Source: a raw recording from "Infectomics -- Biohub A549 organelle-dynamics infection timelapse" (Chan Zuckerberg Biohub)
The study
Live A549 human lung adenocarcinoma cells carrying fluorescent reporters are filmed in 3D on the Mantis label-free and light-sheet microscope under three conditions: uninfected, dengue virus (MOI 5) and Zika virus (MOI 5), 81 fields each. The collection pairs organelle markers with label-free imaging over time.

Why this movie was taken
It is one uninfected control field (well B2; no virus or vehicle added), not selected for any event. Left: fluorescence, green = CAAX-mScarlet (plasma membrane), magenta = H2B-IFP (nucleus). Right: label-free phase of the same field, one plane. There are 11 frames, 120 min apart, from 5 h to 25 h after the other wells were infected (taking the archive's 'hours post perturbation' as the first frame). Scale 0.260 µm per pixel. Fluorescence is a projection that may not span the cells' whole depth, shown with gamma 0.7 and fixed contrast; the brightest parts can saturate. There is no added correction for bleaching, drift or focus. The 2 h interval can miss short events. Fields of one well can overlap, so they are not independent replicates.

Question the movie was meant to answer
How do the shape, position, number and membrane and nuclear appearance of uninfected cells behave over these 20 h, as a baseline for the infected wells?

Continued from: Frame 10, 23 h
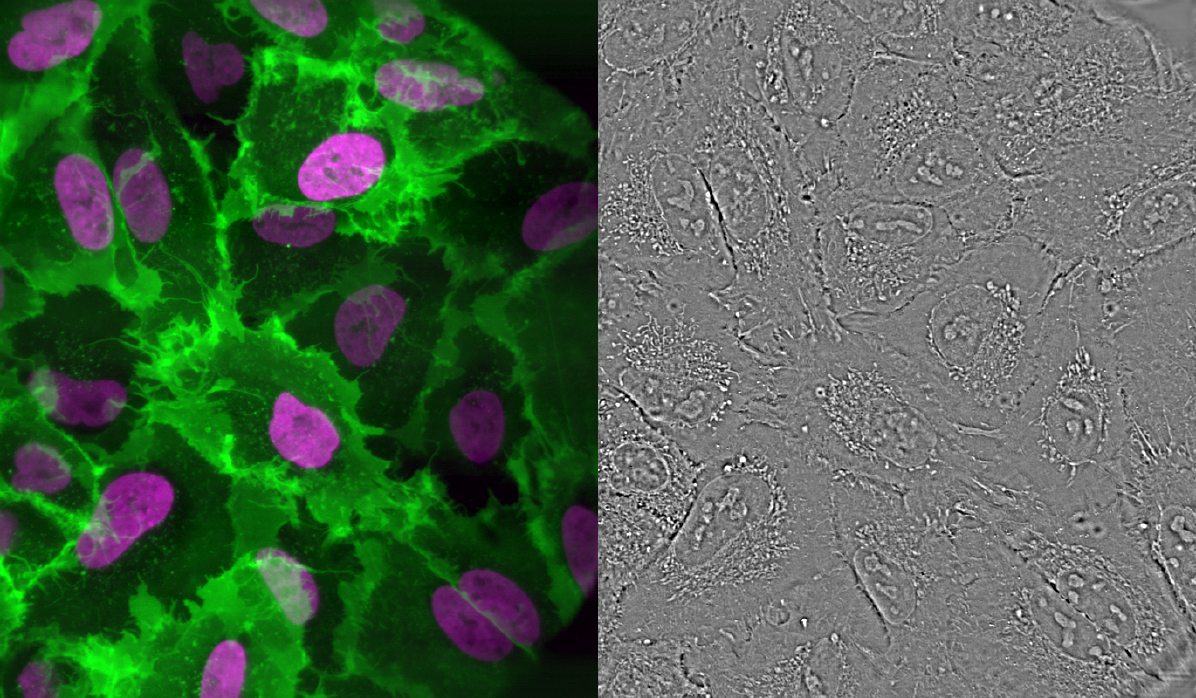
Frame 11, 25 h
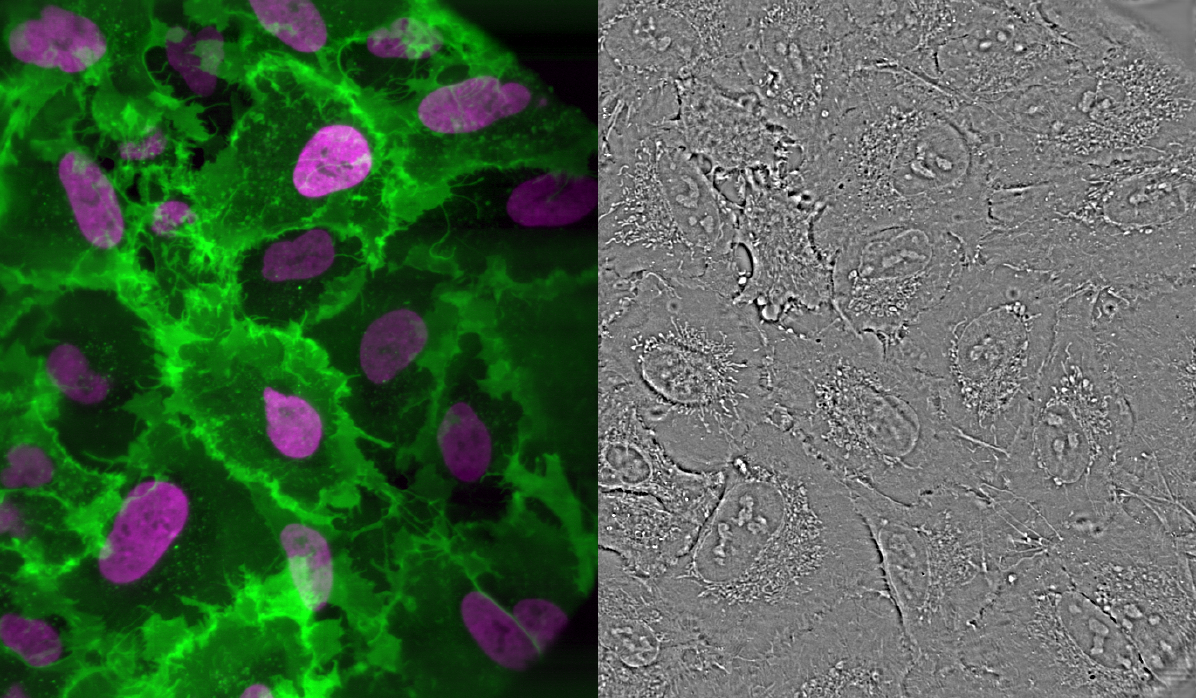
Another division has probably occurred, again between frames. At upper left, one of the two tightly apposed nuclei has disappeared while its neighbour stays put. In its place lie two much smaller, similarly dim nuclei, about 20 µm apart, in thick granular cells with blebbed edges in phase and gaps around them. Each covers under a third of the former nucleus's area. These look like daughters just after cytokinesis, earlier in respreading than the mid-sheet pair at 9 h or the pair at 15 h. Apoptotic fragmentation is less likely, because two similar nuclei remain without bright, condensed chromatin.

The lower-centre nucleus keeps its beak, now sharper, while its other notches have smoothed, suggesting a sustained local pull or squeeze. The large, notched nucleus at lower left is now a smooth oval, so that deformation was reversible. The two lower-right cells keep a membrane border between their nuclei. A faint H2B body still lies just beyond the smaller lobe of the lobed nucleus.

Across 20 h, this uninfected field therefore shows membrane ruffling, nuclear distortion, transient gaps and rounding, with one cell caught in mitosis and three further divisions inferred, the earliest from a rounded sister pair at 7 h.

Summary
A549 cells crawl by actin-driven protrusion, exchange contacts and divide, while cytoskeletal forces probably bend their nuclei. At 5 h they formed a loose sheet with large open spaces. At 7 h a left-edge cell had become two rounded sisters with matching small H2B masses; by 9 h they had respread with intact nuclei, and they stayed compact for many hours. A second, mid-sheet pair of dim, indented nuclei first seen at 9 h was flattening by 11 h, as early-G1 daughters would. At 13 h, one cell that had shown a bilobed nucleus was rounded with condensed H2B. Two decondensed nuclei of equal area flanked its position by 15 h, so mitotic exit and much of respreading took under two hours. Spreading, migration and newcomers then closed most gaps by 21 h, and nuclei moved about 10–22 µm between some frames. Neighbours became tightly apposed while a membrane border still separated them. At 25 h, two small nuclei in thick, blebbed cells probably marked a fourth division. No cell death was seen.

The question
The movie answers this partly. Shape and position are clear: uninfected cells ruffle, retract, overlap and close gaps (5, 11, 15 and 21 h). Nuclei bend and recover while H2B stays diffuse, except around division (the 7 h sister pair, the 13 h mitosis). CAAX stays mainly at edges, ruffles and processes, but overlap and saturation prevent quantification. Visible nuclei rise from roughly 14 to 24, yet one observed and three inferred divisions explain only about four of these; the rest probably entered from outside, so this is not a growth rate. Rounding, blebbing and lobed nuclei therefore cannot alone indicate infection; another control field of the same well also shows a rounded mitotic cell and notched or two-lobed nuclei. These fields cannot give their frequencies or show what the virus changes.

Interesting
A two-lobed nucleus persists from 5 to 25 h without dividing, with a separate H2B body near it from 7 h onward, much fainter at 23 and 25 h. Earlier missegregation and a micronucleus could explain this; the fading could be envelope rupture with H2B loss, or the body leaving the projection. I am confident the lobes persist, moderately confident of a micronucleus, and unsure about the fading. DNA, lamin B1 and cGAS staining in full 3D would test it.

The mother's nucleus was bilobed at 11 h and one probable daughter's was notched from 17 to 25 h; phase outlines match both shapes. A shared weak lamina or local compression could cause this; confidence is low, since other nuclei also fold. Frequent imaging with lamin A/C labelling, then blebbistatin or LINC disruption, would separate these.

By 15–25 h, phase shows granular or thread-like organelles gathered beside many nuclei, often on one side, more clearly than at 5 h. This may be mitochondria or lysosomes polarising as cells spread, or a change of focal plane. The clustering is fairly clear, its identity unknown. Organelle dyes, z-stacks and nocodazole would test it, and matter here because flaviviruses remodel perinuclear membranes.

